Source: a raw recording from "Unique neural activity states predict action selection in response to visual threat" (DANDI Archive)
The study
Behaving adult Drosophila were repeatedly shown a looming visual object, a model of an approaching threat, while calcium signals were recorded across the brain by volumetric two-photon imaging. It asks how a visual threat changes activity across the brain, and how brain state relates to the action the fly then takes.

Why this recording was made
It is one fly (fly-242, 5 days old, sex not recorded) of a collection made to compare brain-wide activity across many presentations. The view is the central brain with the optic lobes at either side. The indicator is GCaMP6f (brighter when calcium rises); the driver line is not given. Left panel: fluorescence at fixed contrast. Right panel: dF/F against the first 1.5 s, orange up, blue down, black zero, range -4% to +4%. The clip runs 0-7 s in 0.1 s steps (71 frames); the loom is on from 2.0 to about 3.0 s, aligned to about 0.5 s. It averages 197 presentations, about 7.6 s apart, and 30 planes (150 µm of depth); volumes were 0.53 s apart, so timing is blurred. Pixels are 1.31 µm; single cells are not resolved. Slow drift was removed, motion not corrected: mottling is photon noise, paired orange and blue edges can be movement, and an even change outside the brain is probably screen light. The fly's movements are not in the file.

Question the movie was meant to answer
Does average fluorescence change around the looming stimulus, and if so where, when and in which direction?

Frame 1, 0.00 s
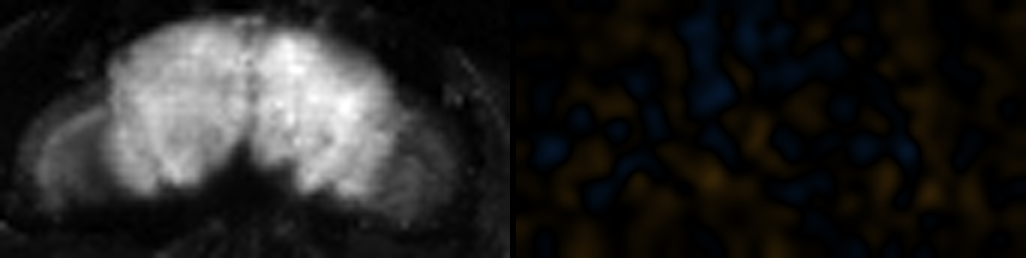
The fly's central brain sits between two optic lobes, and the experiment asks how this network changes when an approaching threat appears. In work on other flies, optic-lobe circuits extract edge motion and expansion, and looming-sensitive visual projection neurons (such as LC4 and LPLC2) carry that signal to glomeruli in the lateral central brain. From there it can reach descending neurons that drive takeoff, freezing or walking, while neuromodulatory state biases which action follows. GCaMP6f reports the calcium that enters active neurons, here pooled over many cells and 150 µm of depth, so a small or mixed population response could cancel out.

The two central-brain hemispheres fluoresce strongly on either side of the midline and the optic lobes are much dimmer, which probably reflects indicator expression and optical access as much as resting calcium; the same caution applies to the brighter hemisphere.

Two seconds before the loom, the brain is at its reference level: dF/F shows only faint, patchy rises and falls that follow no neuropil and extend outside the brain, as photon noise would. This is not a naive rest, however. With looms about 7.6 s apart, the previous threat ended only about 5 s ago, so arousal or adaptation may persist within this baseline.

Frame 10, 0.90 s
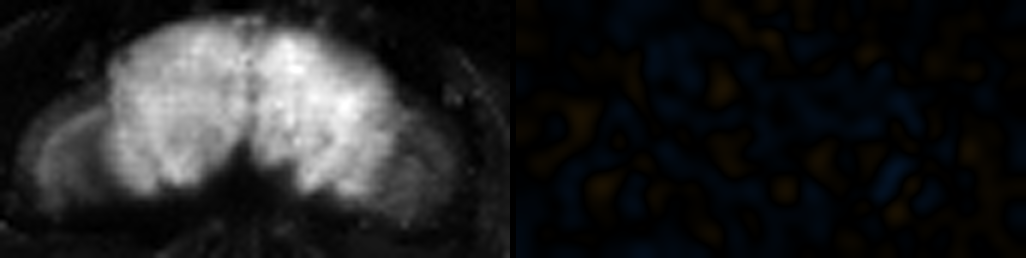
The brain holds its pre-threat level, with no neuropil rising or falling in a sustained way. Faint patches of dF/F, well under the scale limit, swap sign within a few tenths of a second: around 0.2-0.4 s slightly more of the brain sits above reference, and by 0.8-0.9 s slightly more sits below, including the lateral part of the brighter hemisphere. These patches respect neither neuropil borders nor the edge of the brain, so noise remains the likeliest source. Their persistence over neighbouring frames adds little, because slow volume sampling blurs nearby times together.

A small decline could also come from calcium still settling after the previous loom, as GCaMP6f and any arousal fade, but this interval cannot establish that. The reference is the mean of this same period, so a slow drift would appear only as a slight above-then-below tilt. A flat average also does not mean silent neurons: ongoing activity not locked to the loom cancels across 197 presentations.

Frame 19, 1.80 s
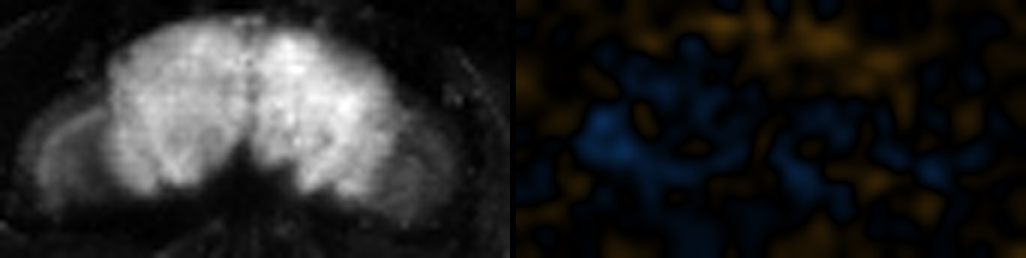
A weak, spatially organised change now develops across the brain just before the nominal loom onset, but it looks at least partly like brain movement. dF/F first dips from about 1.2 s along the dimmer hemisphere's concave margin, most at its lateral end. By 1.4-1.5 s it rises along the opposite, convex margin, and the dip then spreads and deepens, most at the border between the dimmer hemisphere and its optic lobe.

Unlike the earlier sign-swapping patches, this pattern holds and strengthens, so noise alone now explains it less well. The rise follows the brain's edge and spills outside it, as tissue displaced by only about 0.1 µm toward the convex margin would produce; the fly moving could cause that. Such a shift accounts for most of the edge rise but leaves the dip beside the dimmer side's optic lobe largely unexplained.

A real fall in calcium in that lateral neuropil therefore remains possible. Alignment uncertainty and slow volume sampling could place early loom effects before 2.0 s. Anticipation of regularly repeated threats would be a guess, and the indicator shows no clear excitation yet.

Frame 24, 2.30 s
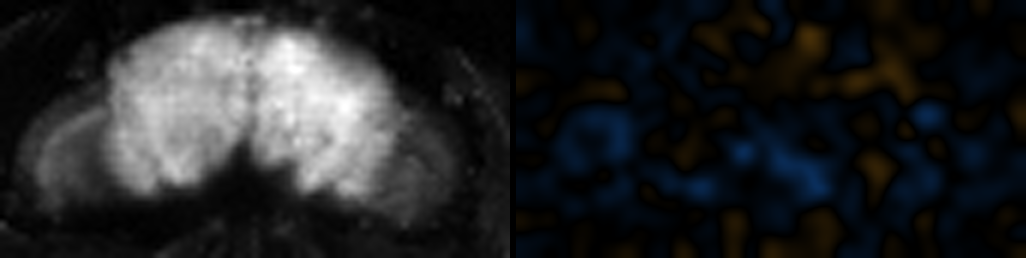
The fly's brain shows no clear excitatory response in the first 0.3 s after nominal loom onset. Neither optic lobe, where the expanding edges should first drive neurons, rises above the patchy background. An early loom may subtend too small an angle to recruit many expansion-sensitive cells, and GCaMP6f's rise time, slow volume sampling and the 0.5 s alignment uncertainty would blur a weak start, so this silence does not yet mean the circuit is unresponsive.

The pre-loom pattern instead continues and redistributes. The dip beside the dimmer hemisphere's optic lobe weakens, while one around the midline notch and the adjoining medial part of the brighter hemisphere strengthens smoothly through 2.0 s. The rise along the convex margin thins into patches. Loss at the concave edge with gain at the convex edge still fits tissue displacement, but their unequal changes argue against a single rigid shift. Noise, or a small real fall in medial calcium, may contribute.

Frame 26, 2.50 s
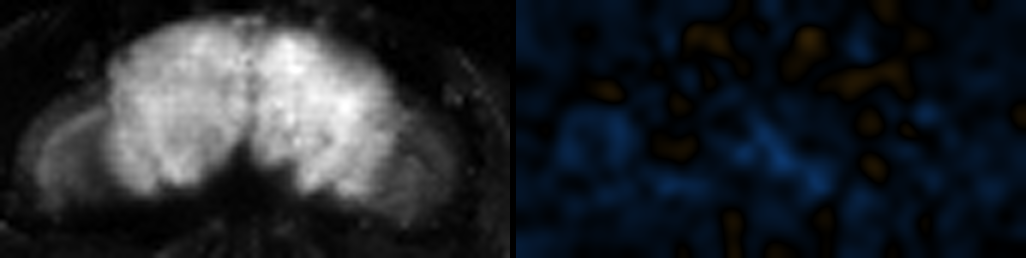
The fly's brain still shows no excitation about half a second into the nominal loom. Instead dF/F slips slightly below reference almost everywhere between 2.3 and 2.5 s. Because the decline also covers the dark surroundings, where there is little indicator, it is probably a drop in stray screen light, as an expanding dark object would cause, rather than falling calcium. If so, it suggests that the stimulus is already growing in the fly's view, although the loom's contrast is not stated.

This shared offset probably also explains why the weak rises along the convex margin shrink, so their fading need not mean neurons are quieting. The oblique dip in the medial brighter hemisphere stays in place and still stands out from the offset, as does the one beside the dimmer hemisphere's optic lobe. Both predate the loom, so tissue displacement or a small real calcium fall remains possible. Any early optic-lobe response is too weak, mixed or delayed by GCaMP6f and volume sampling to emerge here.

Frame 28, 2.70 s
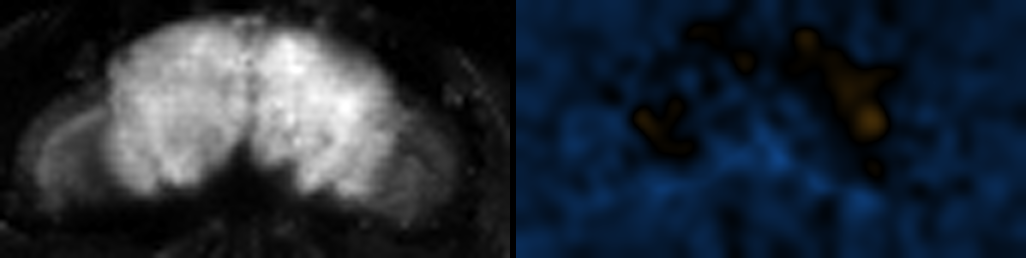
The lateral central brain of both hemispheres may now be starting to respond to the loom. A focus well inside the lateral part of the brighter hemisphere strengthens steadily from 2.5 to 2.7 s and joins a band running toward the convex margin. At nearly the mirror position in the dimmer hemisphere, tissue that was slightly below reference at 2.5 s climbs slightly above it, while nearly everything else, including the dark surroundings, slips further down. Relative to that shared fall, which still looks like dimming screen light as the object expands, both foci gain about equally, roughly 0.8% in 0.2 s.

Their paired, interior position is harder to explain by tissue shift than the earlier edge changes. It is roughly where visual projection neurons deliver looming signals in other flies (PMC5293491), so rising calcium there is plausible, though still weak. Neither optic lobe brightens outright, but both fall less than the dark surroundings do, so stray-light loss may be outweighing small signals in this dim tissue.

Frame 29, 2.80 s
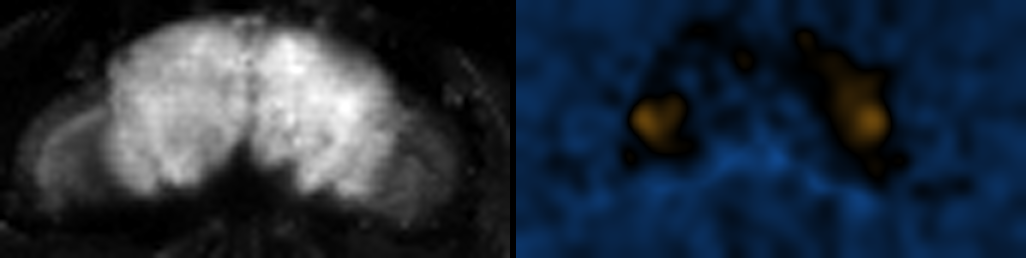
The lateral central brain on both sides is now probably responding to the loom. The weak patch in the dimmer hemisphere grows within 0.1 s into a compact focus that nearly matches the one opposite, and the two lie about equally far from the midline. The brighter hemisphere's focus and its band toward the convex margin also widen, while the dark surroundings keep slipping down.

This strengthens the case for rising calcium: a sideways brain shift would tend to give opposite signs at mirror positions, and stray light would not pick out two interior sites, although movement in depth could still contribute. Visual projection neuron terminals and their lateral targets are likely sources, but depth averaging cannot separate them. The rise stays below about half of the scale limit.

The dimmer side's apparent lag, under 0.1 s, need not be a neural delay, given the slow volume sampling. A site in each optic lobe has now stopped falling with the surroundings and stands about 0.4% above the level stray light alone predicts, so visual neurons there are probably joining in even though they remain below reference. The medial notch stays low.

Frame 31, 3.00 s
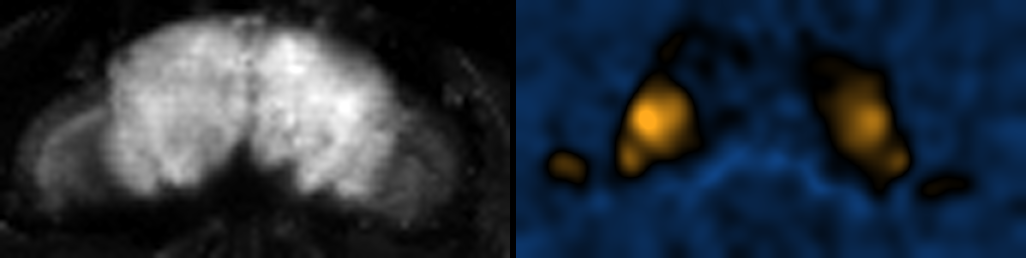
The lateral central brain on both sides is now clearly excited as the loom nears its nominal end, and the optic lobes are active too. The dimmer hemisphere's focus more than doubles in 0.2 s, overtaking the opposite one and reaching the +4% limit at its core. Both responses extend toward the optic-lobe border, and a small patch rises within each optic lobe, clearer beside the dimmer hemisphere.

This acceleration late in the expansion fits looming-sensitive projection neurons recruiting lateral targets as the object fills more of the view. Matched growth inside four separate regions, against surroundings still below reference, makes movement or screen light an unlikely main cause.

The optic lobes' late appearance is mostly a masking effect: measured against the darkened surroundings, they have risen together with the lateral foci, and damping of dim tissue in the dF/F signal makes them look weaker than they are. At this sampling the movie cannot say which came first, so it does not contradict flow from eye to central brain. The stronger response on one side could reflect stimulus position or fly posture, but different baselines also affect dF/F. The medial notch stays low, without clear recruitment.

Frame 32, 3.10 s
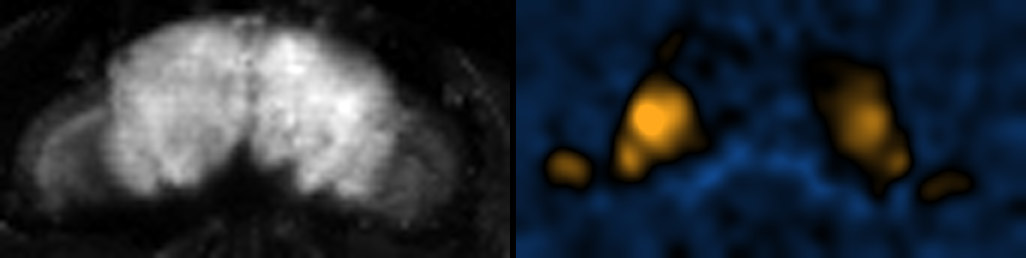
The looming response is still building just after the nominal loom end, but no longer equally on both sides. In the dimmer hemisphere, the core at the +4% limit more than triples in area and the extension toward the optic-lobe border strengthens, while the brighter hemisphere's response barely changes. The optic-lobe patch beside the dimmer hemisphere gains clearly, so visual neurons there are probably still active, although pooled fluorescence cannot name the cell types.

The dark surroundings recover about a quarter of their loss, perhaps as screen light returns with the object's disappearance. That offset adds a little to every region. The brighter hemisphere's response has therefore levelled off or begun to slip, and most of the gain in the optic lobe beside it is explained too; the offset is too small to explain the gains on the dimmer side.

Calcium rising past the nominal end need not mean sustained firing: GCaMP6f lags spikes, and volume sampling and alignment blur timing by about half a second. The midline notch stays low even as the surroundings lift, so the excitation remains lateral.

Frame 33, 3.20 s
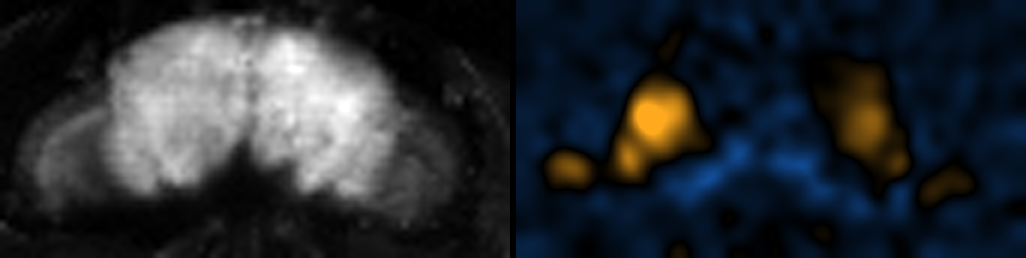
The lateral looming response has stopped growing: the dimmer hemisphere is holding near its peak while the brighter one already declines. The dimmer core stays at about the same size and still sits at the +4% limit, which could hide small further changes. The brighter hemisphere's focus drops from about 2.3% to 2.0%, although the dark surroundings rise further toward reference, as expected if screen light recovers once the object stops or disappears. That shared lift accounts for the slightly wider optic-lobe patches and for the dimmer side's patch almost meeting the central response; beneath it, both optic lobes are easing. Weakening visual drive fits this, with slowly clearing GCaMP6f signal and volume blur prolonging the response.

The tissue along the concave margin, on both sides of the midline notch, goes the other way: its dip holds or deepens while the surroundings lift, so screen light cannot explain it. A post-loom movement shifting this sharp tissue edge could contribute, since the band follows the border and spills beyond it, but a real fall in medial calcium remains possible.

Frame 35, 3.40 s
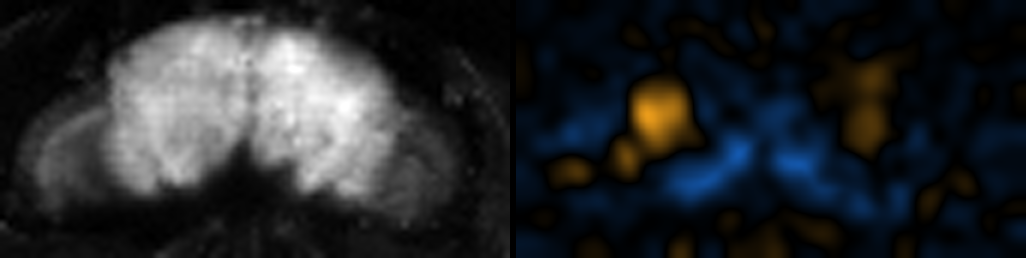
The looming response is now subsiding on both sides, so the dimmer hemisphere's plateau near 3.1-3.2 s was its peak, slightly after the brighter side's. The dimmer hemisphere's core shrinks and drops below the +4% limit by 3.4 s, its extension toward the optic lobe fades, and the opposite focus and both optic-lobe patches weaken. The surroundings meanwhile climb back almost to reference, so returning screen light should be adding signal, and the true decline is probably larger than it looks. Visual drive has probably dropped since the object stopped expanding or disappeared, with calcium cleared and GCaMP6f unbinding it. The remaining central signal need not mean firing continues.

The dip flanking the midline notch deepens and widens on both sides, reaching faintly into the brighter hemisphere's medial tissue. A displacement of about 0.2 µm toward the convex margin could explain only a minor part of it: the expected matching rises there are scattered and resemble the background. A real medial calcium decrease, perhaps inhibition or reduced ongoing activity, is therefore plausible, as is movement in depth.

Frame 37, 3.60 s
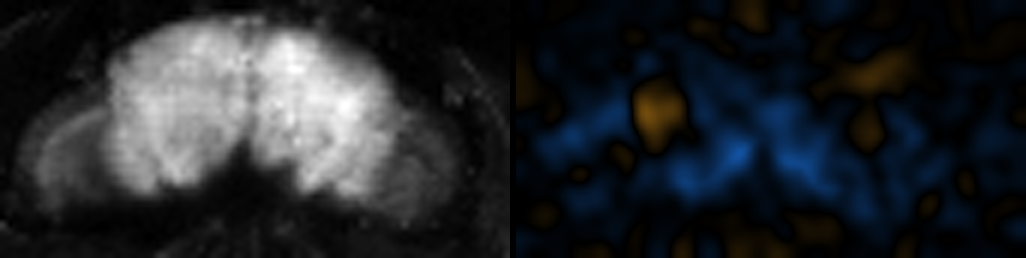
The looming response is collapsing quickly, so strong firing in the lateral neurons has probably ended. The dimmer hemisphere's focus roughly halves between 3.4 and 3.6 s, its extension toward the optic lobe almost disappears, and both optic-lobe patches shrink to the level of background speckle. Such a fall is about as fast as GCaMP6f normally clears, leaving little room for sustained activity. The brighter hemisphere's deep focus also fades, but its band near the convex margin lasts better; that could be slower activity or tissue displacement.

The decrease is meanwhile becoming less tied to the brain's edge. Its strongest part along the dimmer side's concave margin eases, while weak negative dF/F spreads into medial tissue on both sides and strengthens beside the dimmer side's optic lobe. The surroundings stay near reference, so screen light is an unlikely cause, and a simple edge shift explains this spread less well. Broad post-loom suppression is plausible, but movement in depth could also dim interior tissue.

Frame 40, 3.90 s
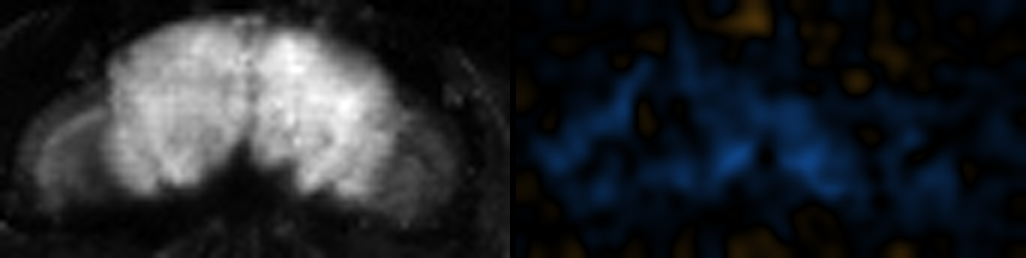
The lateral looming response is essentially over about 0.9 s after the nominal loom end, leaving no sign of sustained excitation in this average. The dimmer hemisphere's focus shrinks steadily to a faint remnant by 3.9 s, a decline compatible with GCaMP6f clearance blurred by volume sampling. The opposite focus goes too, and its band near the convex margin breaks into background-like speckle by 3.8 s, so that band's earlier persistence was brief and gives little support for slower activity.

What remains is a weak, brain-wide decrease, averaging about 0.5% across the central brain. It holds on both sides of the midline notch and extends into both optic lobes, while the surroundings stay near reference. The central foci return only to about zero, whereas medial tissue that was never clearly excited stays lowest, so the decrease is not simply an undershoot of the responding neurons. In the optic lobes, however, the two sites that had responded now sit 0.8-0.9% below reference, lower than the lobes' average, so some undershoot or inhibition there is possible. Reduced ongoing activity is plausible more broadly, but movement in depth could contribute.

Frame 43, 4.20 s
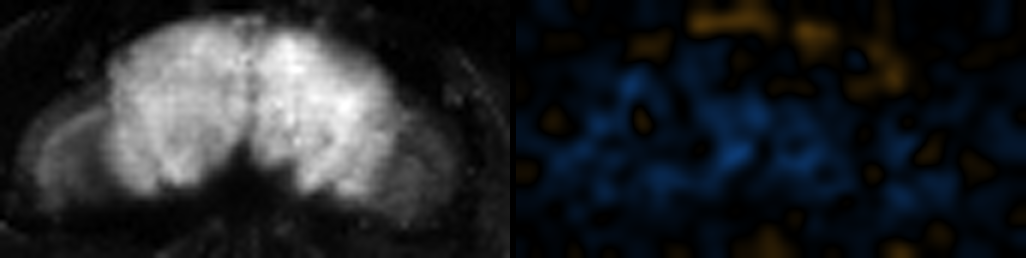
The brain-wide decrease is starting to lift unevenly, and no second wave of excitation follows the looming response. In the brighter hemisphere, the negative dF/F beside the midline notch fades and breaks up between 3.9 and 4.2 s, while the dip on the notch's dimmer side holds better. The dip beside that side's optic lobe also fragments. The former lateral foci stay near zero, so any recovery is in tissue that was depressed rather than in the looming-responsive sites.

A rise meanwhile strengthens along the convex margin, most clearly at the midline and over the brighter hemisphere. It follows the brain's outline and lies partly outside it, so tissue displacement, perhaps from the fly moving or changing posture after the loom, is likelier than newly active neurons. Because this rise grows as the opposite dip eases, one rigid shift cannot explain both. Ongoing activity may be recovering from mild suppression, but movement in depth or noise could also contribute.

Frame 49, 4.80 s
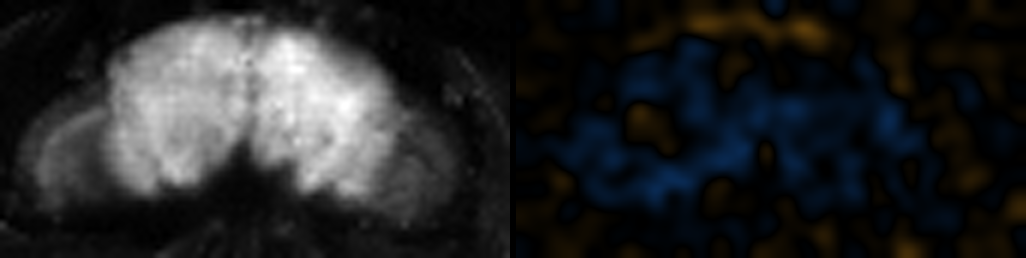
The brain-wide decrease has stopped lifting and now persists, shallower than at its deepest. The central brain averages about 0.3% below reference, against nearly 0.5% at 3.8-3.9 s, and has changed little since 4.2 s. Negative dF/F joins into a more continuous field across both central hemispheres by 4.8 s. It strengthens toward the lateral end of the dimmer side's concave margin and at the brighter side's lateral border, while easing beside the notch. The surroundings sit at or slightly above reference, so dimmer screen light cannot cause it, and its match to the brain favours reduced ongoing activity, although movement in depth remains possible.

The convex-margin rise narrows toward the midline without vanishing, so some displacement probably persists. A weak patch in the dimmer hemisphere's lateral tissue grows slowly near the former looming focus, but similar patches outside the brain argue against calling it renewed firing.

Lingering excitation from the previous loom is a poor explanation for the decrease: a decaying response should be higher 1.8 s after a loom than in the later pre-loom baseline. Slow post-loom suppression fits better.

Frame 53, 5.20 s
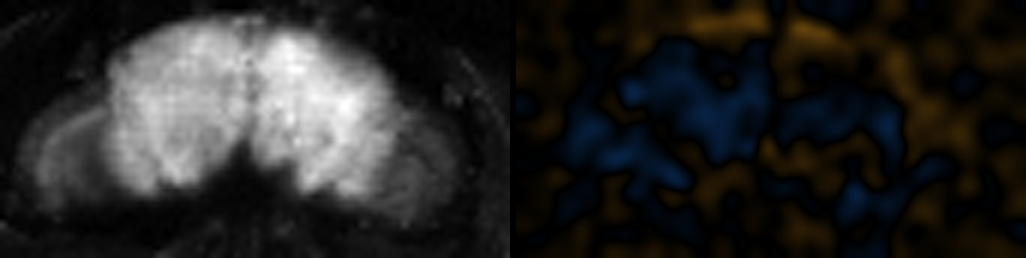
The brain-wide decrease is retreating from the tissue near the concave margin but persists deeper in both hemispheres. Between 4.8 and 5.2 s, the dip along the dimmer side's concave margin shrinks to a remnant near its optic lobe, and weakly positive dF/F replaces its medial part. The ventral part of the brighter hemisphere also breaks up, while the dimmer side's medial interior and a band across the brighter hemisphere stay low.

The convex-margin rise changes little, so it is no longer matched by a fall at the opposite edge, and one rigid shift explains the pattern even less well. Ongoing activity may be recovering unevenly from mild suppression, but movement in depth remains possible. The surroundings also sit slightly above reference, so a small shared lift could exaggerate the recovery.

The weak patch near the dimmer side's former looming focus fades and loses its compact form, which further weakens the idea of renewed firing there.

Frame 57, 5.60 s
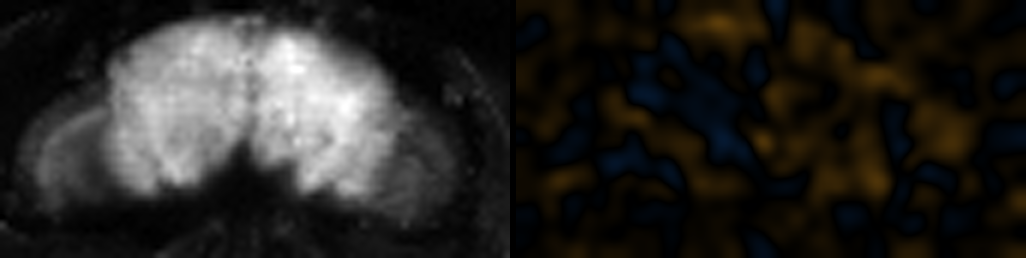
The brain-wide decrease is now ending in the brighter hemisphere and shrinking in the other, so most of the central brain is back near its pre-threat level about 2.6 s after the nominal loom end. The band across the brighter hemisphere thins steadily from 5.2 s, breaks up by 5.5 s and gives way to weakly positive dF/F. The dimmer side's broad medial dip contracts to a faint oblique strip. If the decrease was mild suppression, ongoing activity is probably recovering, sooner on one side.

The brighter hemisphere already averages about 0.4% above reference, more than most patches outside the brain, so it is moving slightly past recovery; that is still too weak and diffuse to show renewed firing. The surroundings change little overall, which argues against screen light as the main cause.

The convex-margin rise also weakens and fragments over the brighter hemisphere as the dip beneath it clears. That shared timing makes brain movement, including in depth, a stronger alternative than I allowed at 5.20 s: the fly may be settling back to its earlier posture.

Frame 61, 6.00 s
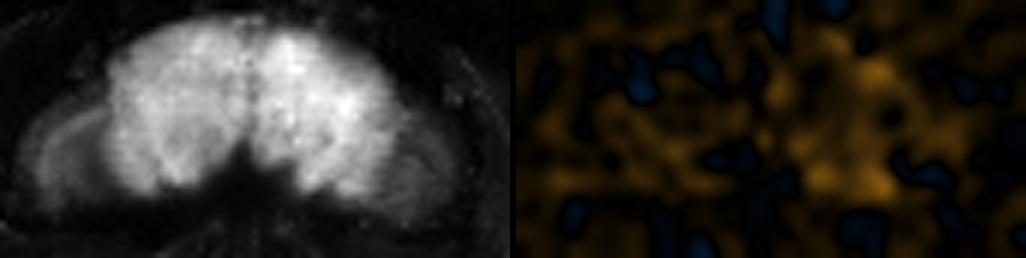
The brighter hemisphere's weak rise above its pre-threat level is now established, while the dimmer side's decrease is nearly over. Between 5.6 and 6.0 s, the dimmer side's oblique dip breaks into small remnants near the convex margin and beside the notch. Across the brighter hemisphere, positive dF/F strengthens smoothly to about 0.7% on average, most at its lateral shoulder and along its ventral lobes, and exceeds most patches outside the brain. The dimmer hemisphere and both optic lobes average only about 0.3%.

Gain at both the convex and concave margins is hard to explain by a sideways shift, and the much smaller lift in the surroundings argues against screen light. A modest rebound of ongoing activity, perhaps linked to posture or walking, is plausible, since walking raises activity across the fly brain in other work (PMC6395010), but movement in depth could brighten one hemisphere similarly. The strongest sites are marginal and there is no matching opposite focus, so this does not resemble the looming response. With looms about 7.6 s apart, a loom-locked rise should fade toward baseline within the next second or two.

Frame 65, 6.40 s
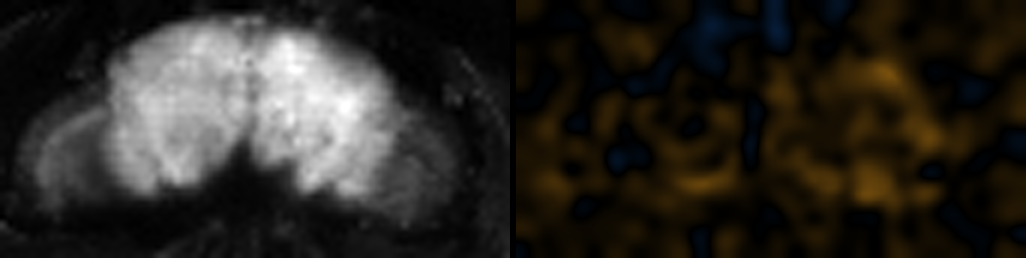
The brighter hemisphere's weak rise has stopped growing and is starting to ease, so the possible rebound of ongoing activity has not developed into a second response. Its lateral shoulder holds until about 6.3 s, then weakens and narrows toward the margin. The more medial ventral lobe fades steadily, while weak positive dF/F persists along the border with the optic lobe. Neither former looming focus revives.

The dimmer hemisphere instead develops an edge pattern: a dip grows along its convex margin near the midline, partly outside the brain, while a narrow rise strengthens along the concave margin. This is roughly the reverse of the earlier convex-gain, concave-loss pattern, so tissue displaced by about 0.2 µm after the loom has probably moved back about 0.1 µm beyond its reference position, perhaps as the fly's posture changes. That also strengthens movement as an explanation for the brighter side's marginal rise. A small recovery of calcium may contribute to its broader interior signal, but this average cannot separate the two.

